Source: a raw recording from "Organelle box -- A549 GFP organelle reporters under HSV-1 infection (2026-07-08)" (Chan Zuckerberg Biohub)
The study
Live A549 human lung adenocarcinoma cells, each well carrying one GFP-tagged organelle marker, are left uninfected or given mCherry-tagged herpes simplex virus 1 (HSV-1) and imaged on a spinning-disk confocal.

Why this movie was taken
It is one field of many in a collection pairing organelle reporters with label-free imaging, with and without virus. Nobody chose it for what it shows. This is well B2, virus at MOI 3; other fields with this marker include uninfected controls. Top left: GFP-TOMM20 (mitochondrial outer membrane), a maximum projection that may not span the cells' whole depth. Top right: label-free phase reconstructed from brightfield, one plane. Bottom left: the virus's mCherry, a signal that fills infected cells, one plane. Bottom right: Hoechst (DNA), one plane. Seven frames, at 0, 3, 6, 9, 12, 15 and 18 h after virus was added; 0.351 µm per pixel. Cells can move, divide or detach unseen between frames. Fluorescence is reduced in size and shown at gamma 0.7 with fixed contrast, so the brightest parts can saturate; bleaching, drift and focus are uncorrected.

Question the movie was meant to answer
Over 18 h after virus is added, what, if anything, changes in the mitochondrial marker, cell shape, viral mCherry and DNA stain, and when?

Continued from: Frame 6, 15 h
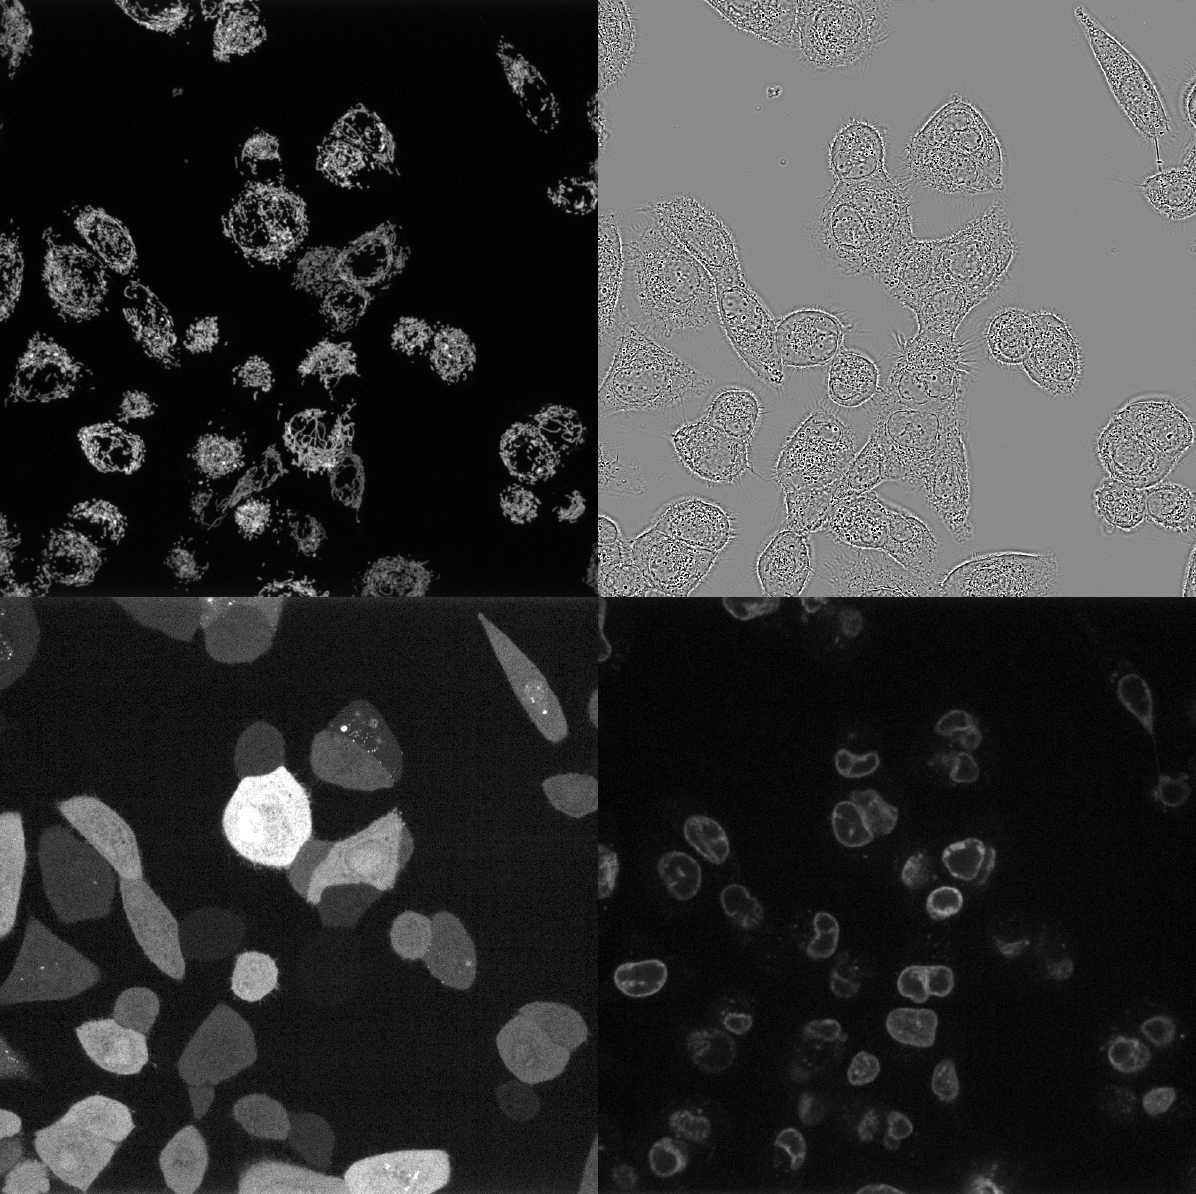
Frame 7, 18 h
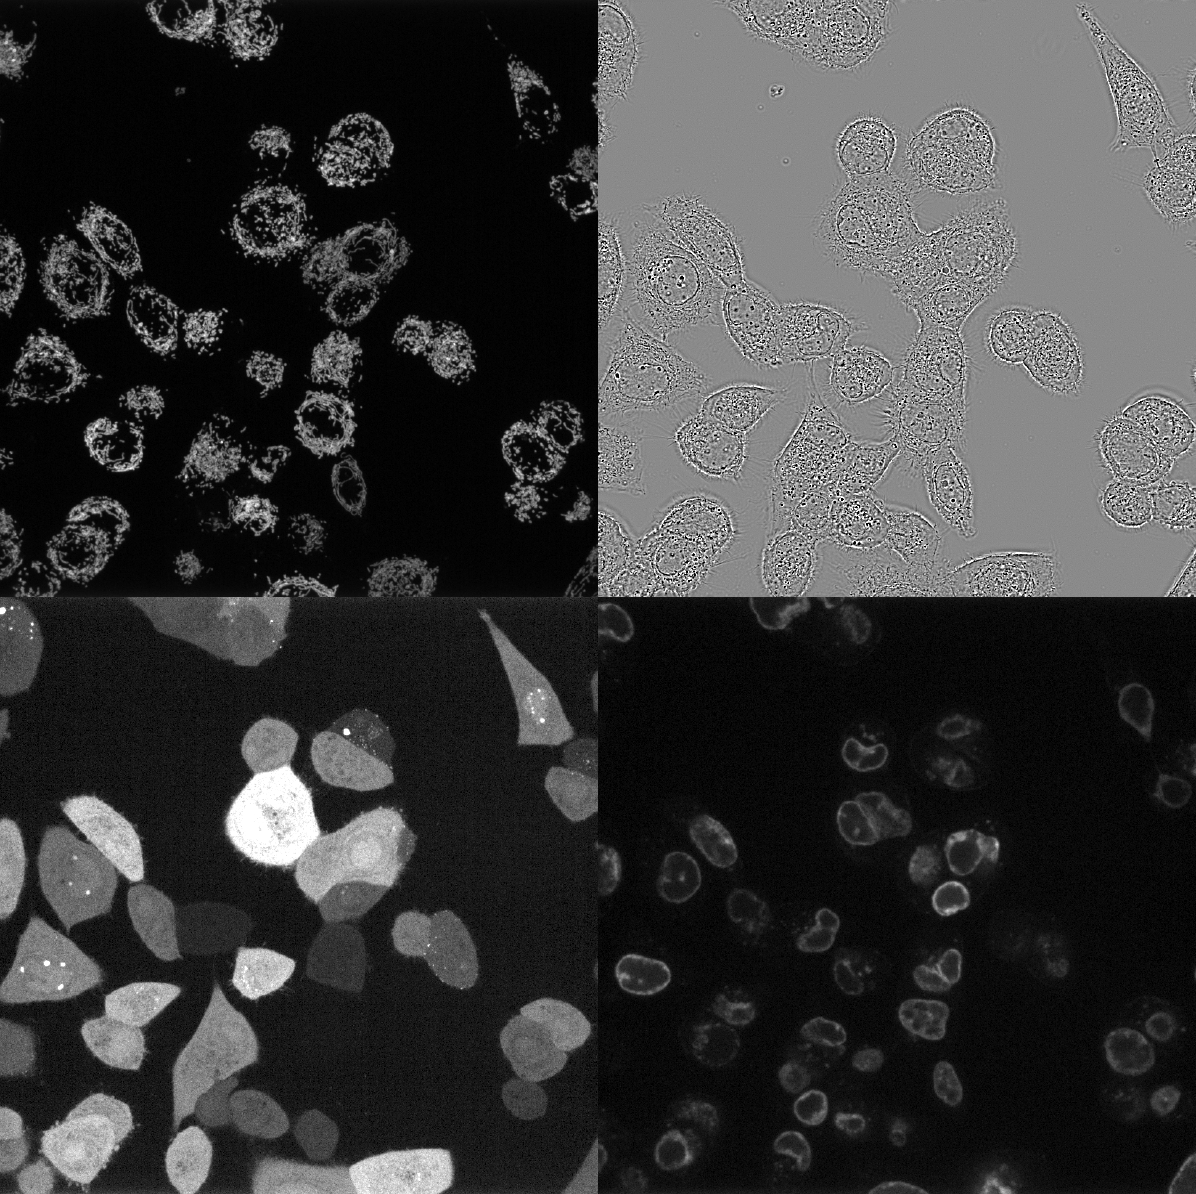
Infection is now deepening within cells more than recruiting new ones. The small cell above the brightest one and the large lower-central cell have accumulated much more mCherry, and the central cell with the lobed nucleus has become clearly, though weakly, positive. mCherry foci have enlarged or brightened in several cells, notably the triangular left-hand cell, suggesting coalescence or growth, though their identity remains unknown.

The central cell that was mCherry-negative at 15 h has replaced its radiating tubules with a shorter, tighter ring around its nucleus, and its mCherry now lies just above the background beside it. It therefore appears to be starting late on the course its neighbours followed. Dark patches in its chromatin are not new, having been visible since 3 h, and are probably nucleoli rather than replication compartments. A dimly TOMM20-labelled cell just below remains mCherry-negative and keeps long filaments. Elsewhere, TOMM20 is increasingly granular, with free tubule ends at 16.7 per 35 µm of network, their highest value. The paired cells of the upper island have rounded up.

Two neighbours in the upper island, the cell once called dim and the one beside it, now have nearly equal mCherry where a sharp step separated them at 15 h. Their cytoplasms may have joined, though overlap or independent expression could also level the signal.

Shape remains dynamic: one left-hand spindle cell shortened and dimmed, while other positive cells spread. Many chromatin rims persist without widespread detachment or obvious lysis, so most infected cells remain structurally intact at 18 h.

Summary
From other work, HSV-1 delivers its genome to the nucleus, expresses genes in a cascade and replicates in compartments that displace host chromatin, while also altering the cytoskeleton and organelles. At 0 to 3 h these A549 cells stayed spread and mCherry-negative, and some kept dividing. Their mitochondria lengthened into clear tubules from 3 h, most strongly at 6 h, suggesting net fusion. By 6 h mCherry appeared faintly in three or four cells, and many cells, some still negative, had contracted onto retraction fibres. By 9 h about fourteen cells were clearly positive, the first nuclei had chromatin rims around cleared interiors, and two neighbours had probably fused into the brightest cell. Expression spread to about thirty cells at 12 h and most by 15 h, while mitochondria became shorter and more granular. By 18 h mCherry mainly intensified within already positive cells, and foci grew or brightened. Some contracted cells had respread, and most cells remained attached without obvious lysis. The order is broadly shared, but each cell keeps its own timing.

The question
All four readouts change. TOMM20 shifts from short, grainy mitochondria (0 h) to tubules (3 h, peaking at 6 h), then to fragments (from 9 to 12 h, widespread by 15 to 18 h). Cells contract from 6 h, most at 12 h, some reversibly. mCherry is detectable from 6 h and widespread by 15 h. Chromatin margination is clear at 9 h and common at 15 to 18 h.

Three uninfected fields put these changes in context. Their cells spread to near confluence, stayed free of mCherry-filled cells, showed no widespread chromatin rims and had no 6 h drop in free tubule ends. Two other infected fields repeated the elongation, the later rise in free ends and the loss of spread area. These changes therefore belong to the virus-treated wells, although the fields do not show which viral step causes them. Hoechst roughly halved in controls too, through bleaching or dilution; the steeper fall here, lowest at 12 h when cells were most contracted, probably includes nuclei leaving the plane. Three-hour gaps still blur the order of events.

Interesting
1. Mitochondria elongated before or around the first mCherry, then fragmented. Free tubule ends went from 13.8 (0 h) to 10.9 (6 h) and 16.7 (18 h) per 35 µm of traced network. Other studies report elongation and branching (PMC9262197) or, in a different human cell line, fragmentation at 18 h (PMC8609356); here both occur in sequence. One central cell elongated only at 15 h, then tightened its network as faint mCherry appeared at 18 h, fitting the same course run late. I am fairly sure of the sequence, unsure of its cause; rounding also changes how tubules overlap. Compare UV-inactivated-virus wells, measuring network length in z-stacks.

2. mCherry foci do not simply follow expression level. In the paired cells of the upper island at 15 to 18 h, the dimmer cell has bright foci, while its brighter partner has none comparable. They could be aggregates, lysosomes or viral assemblies. The difference is clear, though one plane could miss foci. Test with capsid and lysosome markers, or correlative electron microscopy.

3. Some infected cells may fuse. The brightest cell replaced two neighbours between 6 and 9 h, with two nuclei, even mCherry and about their combined TOMM20; a lower-central pair may have followed by 15 h. Wild-type HSV-1 rarely fuses cells (PMC5962101), and overlap is an alternative. Confidence is moderate for the first case, low for the second. Test with a membrane dye, finer time steps and mixed cultures carrying two different cytoplasmic labels.

